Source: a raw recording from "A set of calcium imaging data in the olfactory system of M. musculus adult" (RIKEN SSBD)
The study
In vivo two-photon GCaMP imaging of sensory neurons, their glomerular axon terminals and mitral/tufted cells, comparing activity during nasal airflow and during odors at several dilutions.

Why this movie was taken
It is one of a series varying odor dilution and airflow pattern. It shows olfactory bulb mitral/tufted cells (dendrites in glomeruli, inferred; no structure is labelled) with valeraldehyde 1:10000 and one artificial sniff per 0.6 s (both inferred from labels). Both panels show the same 509 x 24 µm strip, 0.66 µm per displayed pixel. Top: GCaMP fluorescence (gray), brighter with higher calcium. Bottom: dF/F against the 41-46 s mean: black no change, red +30%, yellow +80%, white +150% or more, blue -25%, cyan -50%. Frames are 0.106 s apart, each the mean of 3 scans, covering 41.0-60.8 s of a 315 s recording. Odor times were not recorded; the first of six presentations is inferred to start near 48 s (about frame 66) from signals in sampled trials of the series. There is no motion, bleaching or detector-offset correction, and no breathing trace.

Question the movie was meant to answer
Does fluorescence change with the sniff pulses or around the presumed odor time, and if so where, in which direction and for how long?

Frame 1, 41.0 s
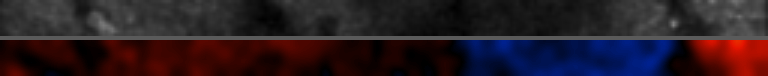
Mitral and tufted cells, the bulb's output neurons, probably fill this strip with their apical dendritic tufts. Each tuft normally sits in one glomerulus, where axons of sensory neurons sharing one odorant receptor release glutamate onto it, while periglomerular and short-axon cells inhibit it and link it to neighbouring glomeruli. From other work, many olfactory sensory neurons also respond to air pressure [PMC8007577], so sniffing without odor can drive or suppress output cells glomerulus by glomerulus. The experiment asks how such airflow-driven activity combines with valeraldehyde input, presumably arriving near 48 s.

At 41.0 s, before that time, the network is already active and uneven. Dendrites in a territory about 140 µm wide, large enough for one big glomerulus or two (the median mouse glomerulus is about 78 µm across [PMC12686850]), hold roughly 10% less calcium than their own 41–46 s average, while those just beyond a narrow gap stand nearly 20% above theirs, and about 30% in their core. Most of the remaining neuropil is only slightly elevated. Opposite signs in near neighbours, with borders that look glomerular, argue against a uniform brightness shift and suggest that each module has its own airflow phase or balance of excitation and inhibition. One frame cannot separate active inhibition from a trough between sniff responses; the following pulses should.

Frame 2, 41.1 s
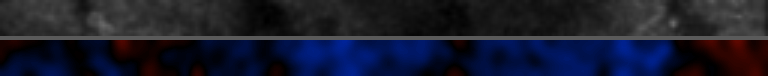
Calcium falls across most of the output-cell neuropil within one 0.1 s step, so several modules are probably leaving activity peaks, perhaps as a sniff response ends. The dendrites beyond the gap drop from nearly 20% above their mean to about 5% above. A territory some 110 µm wide, on the other side of the already low one, goes from slightly raised to about 8% below its mean. Much of the remaining neuropil slips slightly below average.

The territory that was already low barely changes, as if it had reached its trough earlier. That fits modules following one rhythm with different phases, and argues against simple dimming of the whole field. Glutamate input ending, with periglomerular inhibition cutting firing short, would let calcium be cleared, but this drop is fast for GCaMP, so a slight focus change may contribute. Recovery near the next 0.6 s pulse would support sniff locking.

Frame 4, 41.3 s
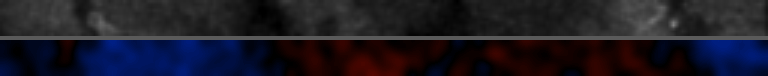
The output-cell modules are rebounding in sequence rather than together. Dendrites in the territory that was low first are back just above their mean by 41.2 s. The neighbouring 110 µm territory meanwhile sinks to its deepest point, about 16% below, then swings to about 4% above within the next 0.1 s. The broad neuropil on its far side and the dendrites beyond the gap have fallen to about 10% below their means and stay there.

This staggered order suggests module-specific timing: glutamate from airflow-sensitive axons may drive some tufts again while inhibition, or simply a lull in input, still holds others low. The opposite signs rule out one global brightness change. However, nearby fine processes change appearance while keeping their positions, so a small focus shift could contribute to these abrupt swings. Less than one presumed 0.6 s cycle has passed, so sniff locking remains untested.

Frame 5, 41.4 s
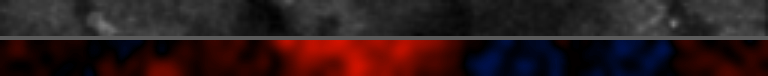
The output-cell modules have now traded places. Dendrites in the 110 µm territory carry on up from about 4% to 17% above their mean, and nearly 25% in their most active part. The adjoining territory that recovered first is already falling, from slightly raised to about 3% below. The broad neuropil and the dendrites beyond the gap, both low at 41.3 s, climb back to slightly above average.

The module that rose first is thus also the first to fall, while its neighbour peaks later. That supports one rhythm with different phases, and makes a steady difference in excitation or inhibition less likely. Airflow-sensitive axons probably excite each glomerulus at its own delay, with periglomerular inhibition perhaps ending the early response.

The rise stops sharply at the same border seen earlier, as expected for separate glomerular inputs, although a slight focus shift could still exaggerate such fast swings. If the rhythm is sniff-locked, the first territory should reach its trough, and the dendrites beyond the gap their peak, near 41.6 s.

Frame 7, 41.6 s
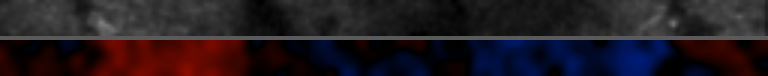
The rhythm has come nearly full circle. One presumed sniff period after 41.0 s, the output cells again show low calcium in the first territory, now about 6–7% below its mean, and slightly raised calcium beyond the gap. This return of sign is what sniff locking predicts, but the dendrites beyond the gap reach only about 8% above their mean, at 41.5 s, not the earlier 18%. Response strength therefore varies between pulses, or the peak is mistimed; one cycle cannot decide.

Meanwhile the 110 µm territory loses its whole rise within 0.2 s, ending near its mean, as a territory about 100 µm wide on its far side climbs to roughly 12% above. That territory has sharp borders and the neuropil beyond it stays near baseline, so the broad neuropil on that side probably contains at least two modules.

Peaks have passed through three adjacent territories in order. Because the rhythm is a cycle and no sniff onset is marked, calling any of them first is only a label. Staggered glutamate input and local inhibition could produce this order, though breathing-linked focus change could add to it.

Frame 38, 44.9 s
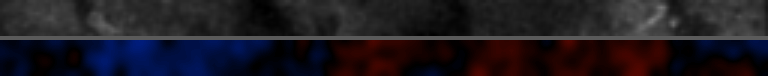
The output cells are still running the same rhythm more than three seconds later, with no lasting rise or fall in calcium, so this is the odor-free pattern against which valeraldehyde should be judged. In the cycle ending at 44.9 s, the peak again passes from the first territory to the 110 µm territory and then to the one on its far side. The dendrites beyond the gap peak with the last of these, at about 22% above their mean and 35% in their core, then fall below it within 0.2 s. One cycle earlier, near 43.9 s, they did not rise above their mean at all, so their drive varies widely from pulse to pulse.

The tissue at 44.9 s closely matches its state at 41.3 s, six presumed sniffs earlier. Phase kept this well makes a loosely timed network rhythm unlikely and supports pacing by airflow, probably through pressure-sensitive axons with glomerulus-specific delays and local inhibition. In the companion recording with continuous airflow the regular 0.6 s rhythm is lost, and fluctuations in the 110 µm territory shrink from about 10% to 2% (standard deviation), as expected if sniff pulses set the pace. The tissue shows no sideways movement at this period; a small focus change remains possible.

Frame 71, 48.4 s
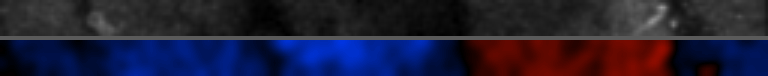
The output cells have reached the presumed valeraldehyde time without leaving their airflow rhythm. Through the cycle ending at 48.4 s, peak calcium again passes from the first territory to the 110 µm territory and then its far-side neighbour, while the dendrites beyond the gap peak at 48.1–48.2 s. Those dendrites reach about 27% above their mean, and 35% in their core, slightly more than their strongest earlier average, and are below it by 48.4 s. The 110 µm territory swings from about 14% below to 17% above and back, so no module yet holds calcium up or down across the cycle.

If odor is already flowing, it has probably not reached the receptors, or this dilution drives these glomeruli too weakly to outdo the airflow input; the inferred onset may also be slightly wrong. The dendrites beyond the gap begin this cycle about 16% below their mean but end it only 5% below, a difference within the cycle-to-cycle variability already seen: the pulse before, near 47.5 s, barely brought them up to their mean. The next few sniffs should show whether valeraldehyde adds to it.

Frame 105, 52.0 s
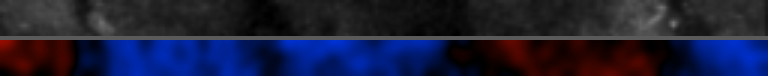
Output cells in two adjacent modules, the far-side neighbour and the neuropil beyond it, have produced a huge calcium response, very probably to valeraldehyde. Both jump together within about 0.1 s near 49.0 s to more than 150% above their means, at least 250% by the raw fluorescence, while their 0.6 s sniff swings before had been only about 10%. Calcium peaks near 49.2 s, sags, and peaks again near 49.8 s. Only the far-side neighbour then makes a clear third peak, at 50.3–50.4 s, so the two modules behave as separate glomeruli. Strong odor-driven glutamate input to both would explain this. The continuous-airflow trial shows the same modules rising at the same time with two peaks, so odor rather than a sniff causes the response, and sniff pulses alone need not explain the first two peaks.

Other output cells lose activity meanwhile. The 110 µm territory misses its two expected peaks and stays 7–20% below its mean until 50.3 s, with only small in-phase ripples left. The dendrites beyond the gap also fail to rise above their mean at two successive pulses. The 140 µm territory keeps cycling, though weakly at first, so airflow has probably not stopped. This selectivity fits lateral inhibition, which in mice reaches each output cell strongly from only about 5% of surrounding glomeruli [PMC6367436], but odor reducing their sensory input is also possible.

The suppressed modules resume on schedule near 50.4–50.5 s. The excited pair fall below 50% by about 50.7 s. By 52.0 s the far-side neighbour has returned to cycling slightly below its mean, while the outer module still cycles 5–20% above its own: a lingering tail of the response rather than its start.

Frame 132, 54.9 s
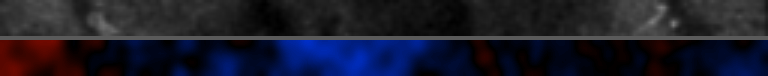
The output cells of the outer module are slowly losing the calcium left by the large response, and the sniff rhythm stands out more clearly on the falling tail. Their calcium peaks about 28% above its mean at 52.3 s, but at only 13–16% in the following cycles, while the average over a cycle falls from about 16% to 8%. In the cycle ending at 54.9 s it sinks to about 2% above its mean at 54.4 s, climbs to about 16% by 54.7 s, then eases to 8%. Prolonged transmitter input, slow calcium clearance or odor lingering in the nose could sustain this tail. A similar but shorter tail follows the response under continuous airflow, which makes focus drift an unlikely cause.

The other modules keep their order. The 110 µm territory still swings about 14% either side of its mean, so its suppression is over. The far-side neighbour reaches only about 1–7% above its mean and averages a few percent below it, perhaps a mild after-response depression. The dendrites beyond the gap peak at just 5–9% in most cycles but at 25% near 53.5 s, as strongly as before odor. That one strong pulse argues against lasting lateral inhibition of these dendrites and points again to variable drive.

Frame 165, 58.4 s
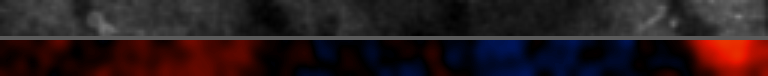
The output cells of the outer module have lost the last of the extra calcium left by the odor response, while their airflow rhythm continues. Averaged over a cycle, their calcium stays about 5–7% above its mean until about 56.5 s, then settles within about 2% of it. It now dips to about 5% below at 57.9–58.0 s and peaks at only 9% above, compared with about 16% at 54.7 s. The tail thus outlasted the large response by about five to six seconds, as odor left the nose, receptors adapted or calcium cleared.

The other modules keep their sequence. The far-side neighbour peaks about 9% above its mean at 58.4 s, close to its pre-odor strength. The first territory makes its strongest peak so far, about 16%, at 56.2 s, so pulse strength varies there too. Dendrites beyond the gap reach about 22% above their mean, with a core near 35%, at 55.9, 56.5 and 58.4 s, but only 8–10% on the two pulses before the last of these. They therefore respond as strongly as before odor, with the same ordinary variability, and show no lasting inhibition.

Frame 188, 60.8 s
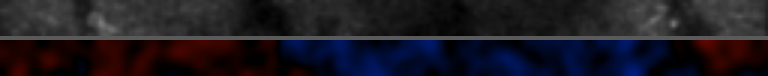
The output cells end the recording on essentially the same airflow rhythm they began with: in this last cycle calcium peaks in the first territory near 60.4–60.5 s, in the 110 µm territory at 60.6 s, and in its far-side neighbour at 60.7–60.8 s. The outer module of the odor-excited pair now swings from about 5% below its mean to 9–10% above, within the range of its cycles before odor, so its response is over.

The dendrites beyond the gap reach about 25% above their mean at 59.0 s and 20% at 60.1–60.2 s, but only about 7–8% on the pulses after each of these. Such weak pulses, seen before as well as after the odor response, reflect variable drive, through uneven sensory input or fluctuating inhibition, rather than lasting lateral inhibition. The brief loss of peaks in these dendrites and in the 110 µm territory during the response has left no trace here. The large rise in the outer module and the far-side neighbour remains the clear odor effect; repeated presentations in this airflow would test the suppression around it.

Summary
Mitral and tufted cells probably receive glutamate in their glomeruli from sensory axons that respond to odor and airflow pressure, with local inhibition shaping the result. Before and after the odor response, calcium in all five modules rises and falls about every 0.6 s, in a fixed cyclic order: the 140 µm territory, then the 110 µm territory about 0.2 s later, then its far-side neighbour, the outer module and the dendrites beyond the gap, roughly 0.1 s later still. No sniff onset is marked, so which comes first is arbitrary.

Near 49.0 s the far-side neighbour and the outer module beyond it jump within about 0.1 s to more than 150% above their means, at least 250% by the raw fluorescence. They peak near 49.2 and 49.8 s, the far-side neighbour again at 50.3–50.4 s, and both fall below 50% by about 50.7 s. Meanwhile the 110 µm territory misses two expected peaks and stays below its mean from about 48.8 to 50.3 s, and the dendrites beyond the gap fail to rise above theirs at two pulses. The rhythm returns on schedule near 50.4–50.5 s. The outer module keeps a small, shrinking excess until about 56.5 s.

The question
The movie answers yes to both parts. Calcium changes with the presumed sniff pulses in every module, typically by about 5–17% either side of the mean, with nearly opposite phases in some neighbours. The companion continuous-airflow recording loses this regular rhythm, and the tissue shows no matching sideways movement, so pacing by airflow is well supported, though there is no pump trace and small focus changes are not excluded.

Around the presumed odor time, two adjacent modules show a large increase lasting about 1.7 s (49.0–50.7 s), followed by a 5–6 s tail in the outer one. The same modules rise at nearly the same time under continuous airflow, so this is very probably the valeraldehyde response, about 1 s after the inferred onset. The 110 µm territory is suppressed for about 1.5 s, and the dendrites beyond the gap probably so for about 1.2 s; the 140 µm territory largely keeps its rhythm. Lasting inhibition after the response is not supported.

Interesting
While its neighbours respond, the 110 µm territory loses most of its airflow peaks, down to small in-phase ripples, yet resumes on schedule. Lateral inhibition from the excited modules may briefly override its airflow input; strong inhibition reaches each output cell from only about 5% of surrounding glomeruli [PMC6367436], which could explain why the 140 µm territory is spared. Odor could instead reduce the sensory input. An airflow pause is less likely because the 140 µm territory keeps cycling. Under continuous airflow, where there is little rhythm to remove, no clear dip appears despite an equally large response, which also argues against a detector artefact. I am confident of the suppression, less of its cause; blocking GABA receptors and imaging sensory axons would test it.

The far-side neighbour and the dendrites beyond the gap, roughly 300 µm apart, rise and fall nearly together, while the 140 µm territory between them runs almost opposite (41.0, 60.8 s). This favours glomerulus-specific timing over a simple travelling wave. I am fairly sure; changing the airflow period would help.

Dendrites beyond the gap peak anywhere from their mean to about 27% above it. Their airflow drive may depend on breathing phase or fluctuating inhibition; confidence is low. Recording breathing while imaging their sensory axons would separate input from local variation.

